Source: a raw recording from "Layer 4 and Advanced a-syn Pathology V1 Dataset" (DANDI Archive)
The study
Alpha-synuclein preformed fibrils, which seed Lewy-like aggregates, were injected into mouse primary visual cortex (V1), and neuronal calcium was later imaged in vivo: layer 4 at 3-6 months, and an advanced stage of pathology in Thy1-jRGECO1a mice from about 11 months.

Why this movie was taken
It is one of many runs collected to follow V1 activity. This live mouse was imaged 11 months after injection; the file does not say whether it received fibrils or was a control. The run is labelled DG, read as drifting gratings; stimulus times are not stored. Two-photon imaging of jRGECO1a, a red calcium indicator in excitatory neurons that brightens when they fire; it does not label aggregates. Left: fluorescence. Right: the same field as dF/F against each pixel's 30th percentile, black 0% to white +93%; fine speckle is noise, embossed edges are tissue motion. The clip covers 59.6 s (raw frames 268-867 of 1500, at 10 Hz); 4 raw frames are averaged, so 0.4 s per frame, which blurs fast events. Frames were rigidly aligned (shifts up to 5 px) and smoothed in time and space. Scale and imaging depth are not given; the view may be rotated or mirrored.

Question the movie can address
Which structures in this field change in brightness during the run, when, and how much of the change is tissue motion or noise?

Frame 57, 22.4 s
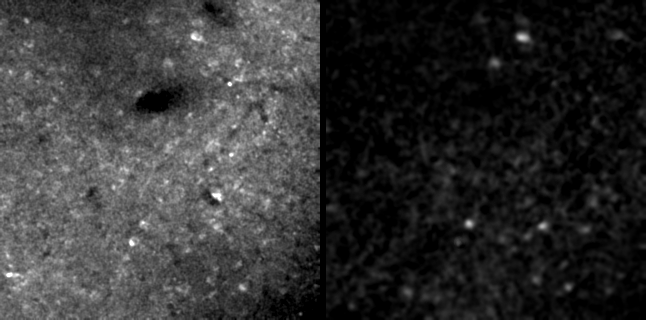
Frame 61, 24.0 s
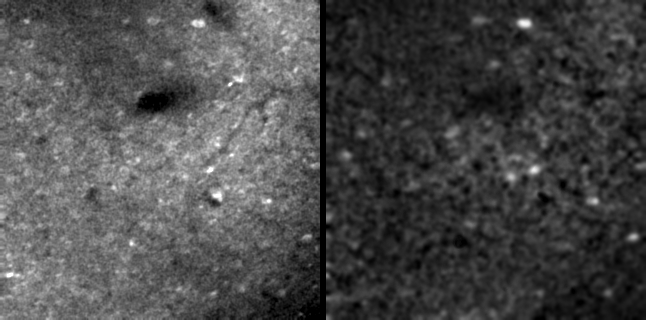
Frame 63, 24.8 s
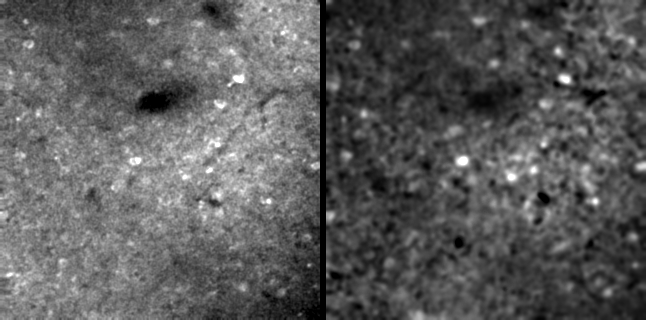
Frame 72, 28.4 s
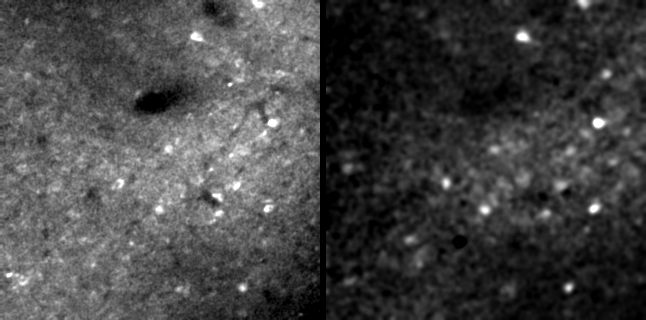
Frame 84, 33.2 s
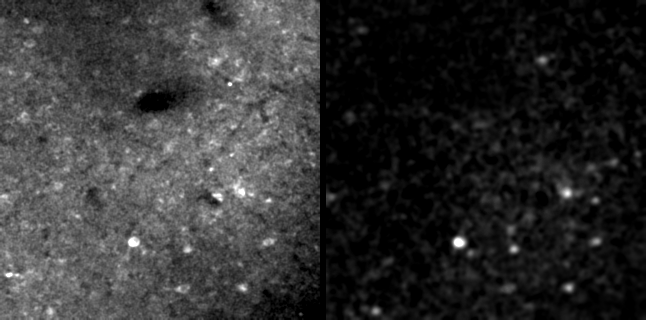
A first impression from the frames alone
Two structures sit below their own baseline, then become strongly active about 2-3 s later. Seen: at 28.4-28.8 s, while neuropil is raised near the usual plane, a small dark hole in dF/F lies immediately right of the bright structure. By 30.0-30.4 s essentially the same place is one of the brightest spots, and it stays raised to 33.2 s. The lower-centre punctum shows the same order: hole at 27.6-30.4 s, climbing from 31.2 s. Meanwhile the right-hand, below-centre and above-vessel structures fall together at 29.2-30.0 s. Inference: one group may be suppressed while another fires and then take over, through inhibition, a change of grating or rebound. The notes describe the active set changing but not this dark-to-bright order in two structures. Residual depth error is the main rival, because the bright structure also keeps a faint hole at 28.4 s.

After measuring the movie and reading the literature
Dark spots before firing need not be suppression
Two spots in mouse visual cortex look dark shortly before they light up; neither clearly dims below its own resting brightness, though one is unusually dim for the glow around it, and dark spots do not generally predict later activity.

What cannot be tested comes first: stimulus times, imaging depth, 10 Hz traces and 900 of the 1500 raw frames are missing, so no cause can be assigned to this event. The general test that could be run, whether dark spots precede firing more than chance, came out against the idea.

The sequence is visible at 2 of 2 named sites, once. The right site is dark in frames 70-74 and bright from 75-76, in the same place within 3 px. The lower-centre cell is dark about 70-79 and half-rises at 79.9. Four of four other timed sites half-fall at 74.5-75.9, as the right site rises at 74.9. A hand-over of activity is therefore seen.

'Below their own baseline' is not. The right site bottoms within about 1% of its baseline while its surround is 20-22% up. The lower cell reads 10-11% low only against a 30th percentile inflated by its own frequent activity; against its quiet stretch it is at 0 to -2%, and it is a hole through most of frames 1-36.

The right site does not fit a simple contrast effect, however. Most sites share the neuropil rise almost fully (median slope 0.96), and only 2 of 26 sites inactive at frames 71-73 are holes. The right site's neuropil-relative deficit appears in all 24 fits tried, at 2 sd or more in 17, shrinking to between -0.8 and -4.3 sd when depth excursions are left out. It had just finished an earlier rise, so a real dip, a smaller share of neuropil and a slight plane offset all remain possible. One fixed punctum falls 16% across frames 70-80 while another holds steady, so slow depth drift is not excluded.

As a rule, holes do not herald firing: 23 of 99 were followed by an onset 1.6-4.8 s later, against 22% by chance. None of the five other movies has an excess, although one has no holes and one only four. At this event 2 of 2 hole sites fired, but so did 12 of 24 other quiet sites.

The record says nothing on this and no source paper was found. Nearest in print is stimulus-locked inactivation of V1 cells (PMC11015011). Nothing new is established: a single hand-over is seen, the lower hole is a baseline and contrast effect, and the right hole is unresolved.

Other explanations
1. Brief suppression or rebound of the right-hand cell (about 15%). For: lowest neuropil-subtracted value outside or inside the window; unique among raised-neuropil frames; holes there survive other baselines. Against: raw level does not fall below its quiet level; it had just been active, so a falling transient also ends there; one event; no hole-to-onset excess in 0 of 6 movies. Suppression of both cells: about 3%, because the lower cell is at its quiet level.

2. Depth change as main cause (about 12%). For: sharp similarity drops near frames 2-3, 34, 54, 63, 82, 105 and 120, with 10 of 60 sites reading as holes at frame 63, the lower site among them; similarity in 70-79 is 0.73-0.76, below the quiet 0.8; one fixed punctum falls from 579 to 486 over frames 70-80; the right-site deficit shrinks when excursion frames are left out of the fit. Against: similarity is steady over 70-79; the other punctum stays at 492-526 (quiet 498). No depth was measured, so a slow drift is not excluded.

3. Different structures at the dark and bright moments (about 3%). Against: positions within 3 px. For: a bright neighbour at about (235, 185) lies close.

4. Lateral motion (about 2%): residual shifts at most 0.45 px in frames 70-80.

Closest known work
Nearest: PMC11015011 (opened, passages): V1 cells selectively inactivated during gratings ('offsemble') while others activate. Same: one group low while another fires. Differs: many trials with stimulus times; here one event, none. Left as new: nothing established.
PMC7815594 (opened, passages): negative deviations when tonically active cells are inhibited; here the low level is not clearly below quiet.
PMC5823956 (opened, passages): subtraction can give negative signals when neuropil exceeds the soma, as at the right site.
PMC7318612 (opened, passages): axial shifts of microns in mouse V1 distort signals; bears on the depth rival.
PMC6181368 (opened, passages): Thy1-jRGECO1a grating responses in V1; no such order in the passages read.
PMC4537103 (opened, passages): reactivation lasting about 2 s after a flashed grating; differs in being flash-locked.
PMC8643497 (opened, passages): hyperreactive S1 nine months after fibril seeding; different area and claim.
PMC8032960 (not opened, abstract only): choice of F0 changes interpretation.

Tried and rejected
- My earlier statement that any quiet compact cell would look dark: rejected. Site slopes on neuropil are near 1 and only 2 of 26 non-active sites are holes.
- Hole-to-onset test: no excess in six movies; three baselines tried in the main movie. The control injected dips before 25% of onsets, so a rare effect in one or two cells would be missed.
- Backward test in five movies: holes before onsets 0.14 v 0.13 in main, no clear excess; 16238545 was higher (0.12 v 0.05, 66 onsets) and left untested.
- Group-to-right-site lag correlation (maximum r 0.59, p=0.00) vanishes without frames 61-92 (8-frame lag 0.53 to -0.17): it is this single event.
- Right-site fits depend on frames chosen: -6 to -7 units (fit included the event), -33, -8 to -44.
- Lower-site fit outside the window: z -0.7, sd 38.7, uninformative.
- Processing: 4-frame averaging and 1-2-1 smoothing blur but would not create a trough of about 4 frames; they make it shallower. The per-pixel percentile over a 600-of-1500-frame excerpt can create 'below baseline', and does at the lower site. Black clipping at 0% hides the size of dips in the right panel. Saturation reaches 55% of pixels at frames 77 and 80, so the right-site peak is a lower bound.

